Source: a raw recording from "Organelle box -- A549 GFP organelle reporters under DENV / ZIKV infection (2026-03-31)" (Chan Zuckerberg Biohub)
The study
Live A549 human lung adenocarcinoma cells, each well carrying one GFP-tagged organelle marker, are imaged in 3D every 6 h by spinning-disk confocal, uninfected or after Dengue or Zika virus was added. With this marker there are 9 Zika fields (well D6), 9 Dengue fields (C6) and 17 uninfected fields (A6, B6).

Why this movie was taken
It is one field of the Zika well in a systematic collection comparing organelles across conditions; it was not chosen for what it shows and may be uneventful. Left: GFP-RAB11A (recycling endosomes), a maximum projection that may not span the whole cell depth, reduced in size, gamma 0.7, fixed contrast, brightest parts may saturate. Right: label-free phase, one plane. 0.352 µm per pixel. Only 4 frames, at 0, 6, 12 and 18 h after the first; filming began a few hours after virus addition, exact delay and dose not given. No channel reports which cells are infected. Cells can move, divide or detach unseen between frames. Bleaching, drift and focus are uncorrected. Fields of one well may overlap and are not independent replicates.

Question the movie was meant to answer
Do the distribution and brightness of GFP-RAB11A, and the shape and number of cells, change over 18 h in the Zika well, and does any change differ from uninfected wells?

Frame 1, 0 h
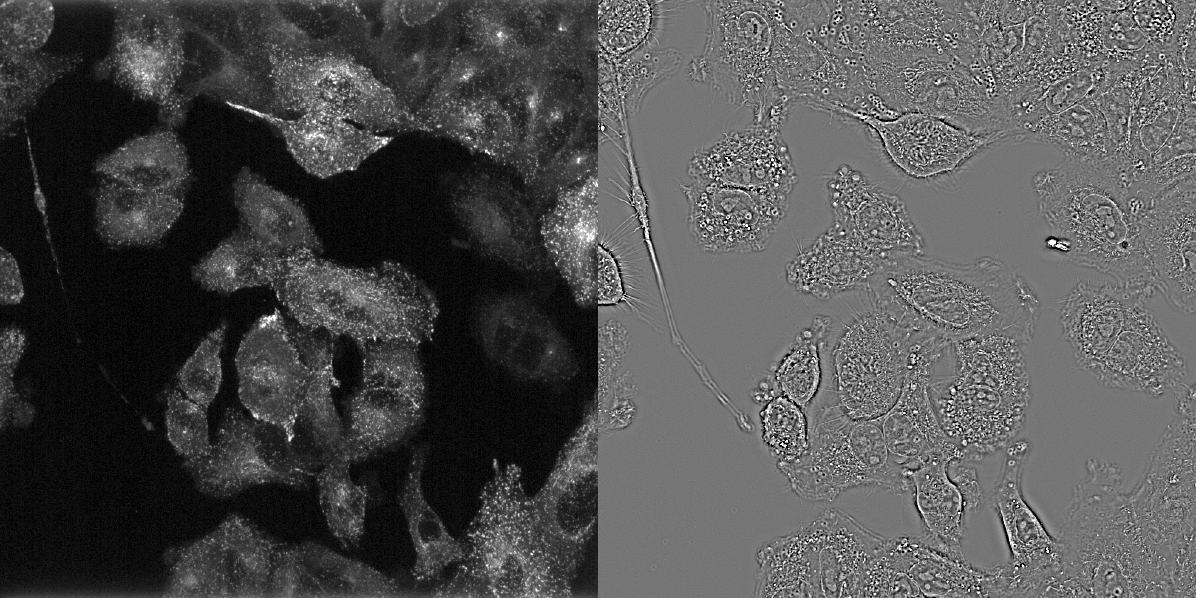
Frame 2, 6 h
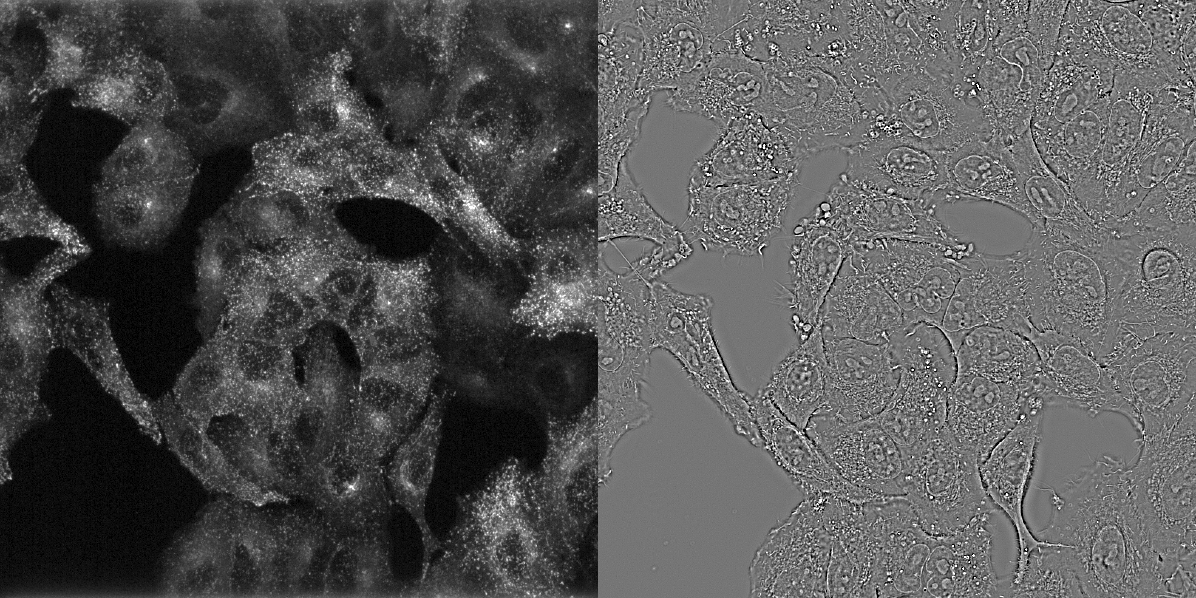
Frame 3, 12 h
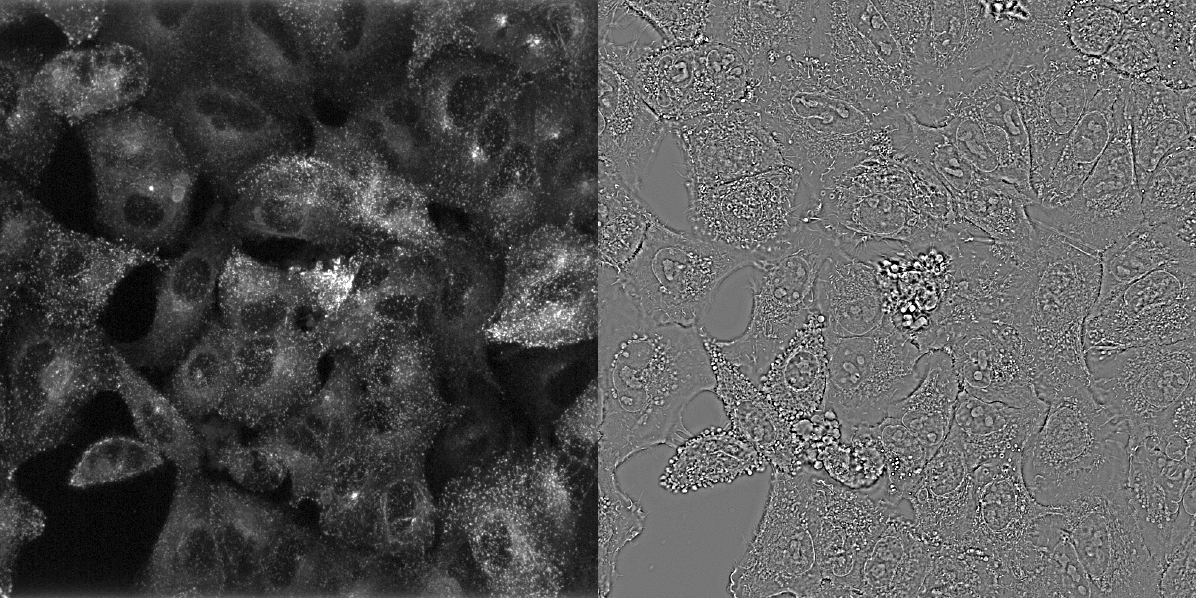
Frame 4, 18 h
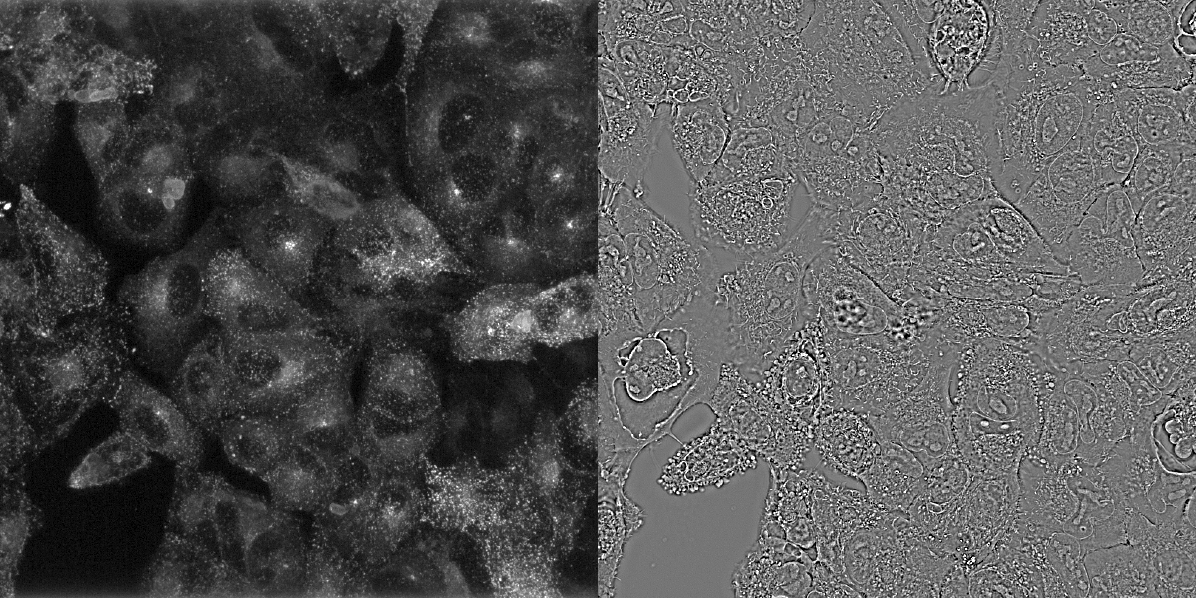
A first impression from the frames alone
Smooth, sharply bounded RAB11A bodies appear late and enlarge. Frames: from 12 h the left pair carries homogeneous, well-edged RAB11A bodies several micrometres across, unlike the punctate carriers. At 18 h they are larger and brighter, and similar ones appear elsewhere, some with phase outlines. Knowledge: RAB11A normally marks small vesicles and tubules, so a filled micrometre-scale body is not its usual form. Inference: candidates are stacked or swollen recycling membrane, a fold or overlap between cells, engulfed material, or virus-altered membrane. Earlier side-by-side viewing found such bodies in three Zika fields and did not recognise them in three uninfected fields, but that was unblinded and from one infected well.

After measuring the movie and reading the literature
Large smooth RAB11A-bright bodies in Zika-well cells
In one field of a Zika-treated well, four lung cells carried six smooth, sharply edged bodies a few micrometres across and rich in the recycling-endosome marker RAB11A after 18 hours of filming, four of them with a clear matching outline in the label-free image; whether the virus causes them, and whether they are hollow compartments, is untested.

What is missing comes first: there are no z-sections, no infection marker, no second organelle stain and no blinded scoring, so neither the viral cause nor the nature of these bodies has been tested.

RAB11A normally marks small recycling carriers and a spot near the centrosome, and that is how the upper-left cell pair looks at 0 and 6 h. At 12 h the lower cell carries two smooth bodies at its edge. At 18 h I scored six such bodies in four cells of this field. Five of six are at least 1.9 times as bright as their surroundings, one only 1.18; all are smoother inside than the nearby cytoplasm. Four of six have a clear closed outline in the independent phase image, one a partial outline and one is ambiguous. They are not saturated or repeated frames.

The first reader's "larger and brighter" holds only in part. The larger pair body brightens, if it is the same one; the small one does not. Joined area rises from about 58 to 76 square micrometres at similar thresholds, but a lower threshold at 12 h removes the growth.

The phase outlines favour membrane-bounded compartments with RAB11A on the limiting membrane. Against this, only three of six have a clearly brighter rim, two are flat and one is centre-bright, so blebs or engulfed pieces of neighbours remain strong rivals. The projection matters: a maximum projection can make a shell, a filled volume and a sheet look alike, and phase shows one plane only. It could not have created the matching phase outlines, but it could have hidden what the bodies are.

Two other Zika fields from the same well have related smooth bodies, mostly ribbons, crescents and patches, some of which may be folds. I recognised none at 18 h in two uninfected fields and one Dengue field. This was unblinded and rests on one Zika well; two automatic detectors failed their own positive controls and one also gave hits in controls. A link to Zika is therefore a lead.

No paper accompanies the record. The nearest paper I opened, by keyword, describes membrane-delimited vacuoles in Zika-infected neural progenitors and cites ER-derived vacuoles. A coronavirus study reports RAB11 reorganisation. Six searches found no report of micrometre-scale RAB11A-bearing bodies in Zika-infected cells; that marker enrichment is the only part left as possibly new.

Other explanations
1. Organelle-free blebs, or pieces of a neighbour pressed into or engulfed by a cell: about 28%. For: filled look in 3 of 6, position at cell edges or contacts, dying cells nearby, round smooth blebs also occur at edges of uninfected cells. Against: those control blebs look dimmer than the cells by eye, while 5 of 6 bodies are at least 1.9 times their surround.
2. Folds or overlapping sheets: about 12% for the round bodies, more for the ribbons in ZIKV_2. Against: closed phase outlines in 4 of 6; a maximum projection does not sum layers, although out-of-focus light can.
3. Apical-type lumen lined by RAB11A: a variant of the main reading; the large pair body abuts the cell contact.
4. Published ER-derived Zika vacuoles with RAB11A only around them: about 10%. For: such vacuoles are reported in other Zika-infected cells. Against: GFP over the bodies exceeds the cytoplasm in 5 of 6. No ER marker here.
5. As to cause: stress, crowding or culture time rather than virus is not excluded. Two control fields (uninfected2_4, DENV_2) were crowded at 18 h without such bodies by eye, which is too few.
6. Saturation or repeated frames: rejected.

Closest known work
Nearest opened: PMC9555206 (keyword passages only). Zika-infected human neural progenitors form membrane-delimited vacuoles by electron microscopy, more at 72 h; it cites ER-derived vacuoles with paraptosis-like death in Zika-infected HeLa cells, fibroblasts and astrocytes. Same: virus, vacuoles. Differs: cell type, and no Rab marker in the passages returned. Left as possibly new: RAB11A enrichment on micrometre-scale bodies in cells of a Zika well.
PMC9124743 (opened, keyword passages): coronavirus IBV compacts the RAB11 compartment; M protein meets RAB11 in vesicular and vacuolar structures. Differs: virus, Vero cells, compaction.
PMC5470047 (attempted from memory as the original vacuolization paper; not in the collection): unread, not used.
Not opened, search openings only: PMC11150555 (Coxiella vacuoles interact with Rab11a for expansion; bacterial); PMC7697661 (cytoplasmic vacuoles in Zika-infected progenitors); PMC10754076 (flavivirus gathers ER in perinuclear compartments).

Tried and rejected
Detector 1 (smooth, bright, sharp edge). At 18 h with edge >=0.11, contrast >=1.9: Zika 1, 4, 4; uninfected 0, 0; Dengue 1. With edge >=0.10: Zika 1, 4, 4; uninfected 1, 1; Dengue 1. Thresholds were chosen after seeing data. Crops show at least three of four ZIKV_5 hits and one of four ZIKV_2 hits are ruffles, debris or pericentrosomal spots, and in the main movie only one of the known sites was found. No frequency claim rests on it.
Detector 2 (threshold tree): tens to over 100 hits per frame in every condition, uninfected included; top-scoring crops were puncta, ruffles and fibres; missed 3 of 7 known bodies. Rejected.
Smooth-patch brightness per cell: 2.64 at 0 h, 2.09, 3.02, 3.79; already high at 0 h with no body visible, as neighbours were included. Not discriminating.
Separate areas: bodies merge in segmentation, so only joined area is given.
Withdrawn after recheck: my earlier statement that brightening is well supported for both pair bodies; the small one is flat.
Folders not obtained through my five openings were not used.

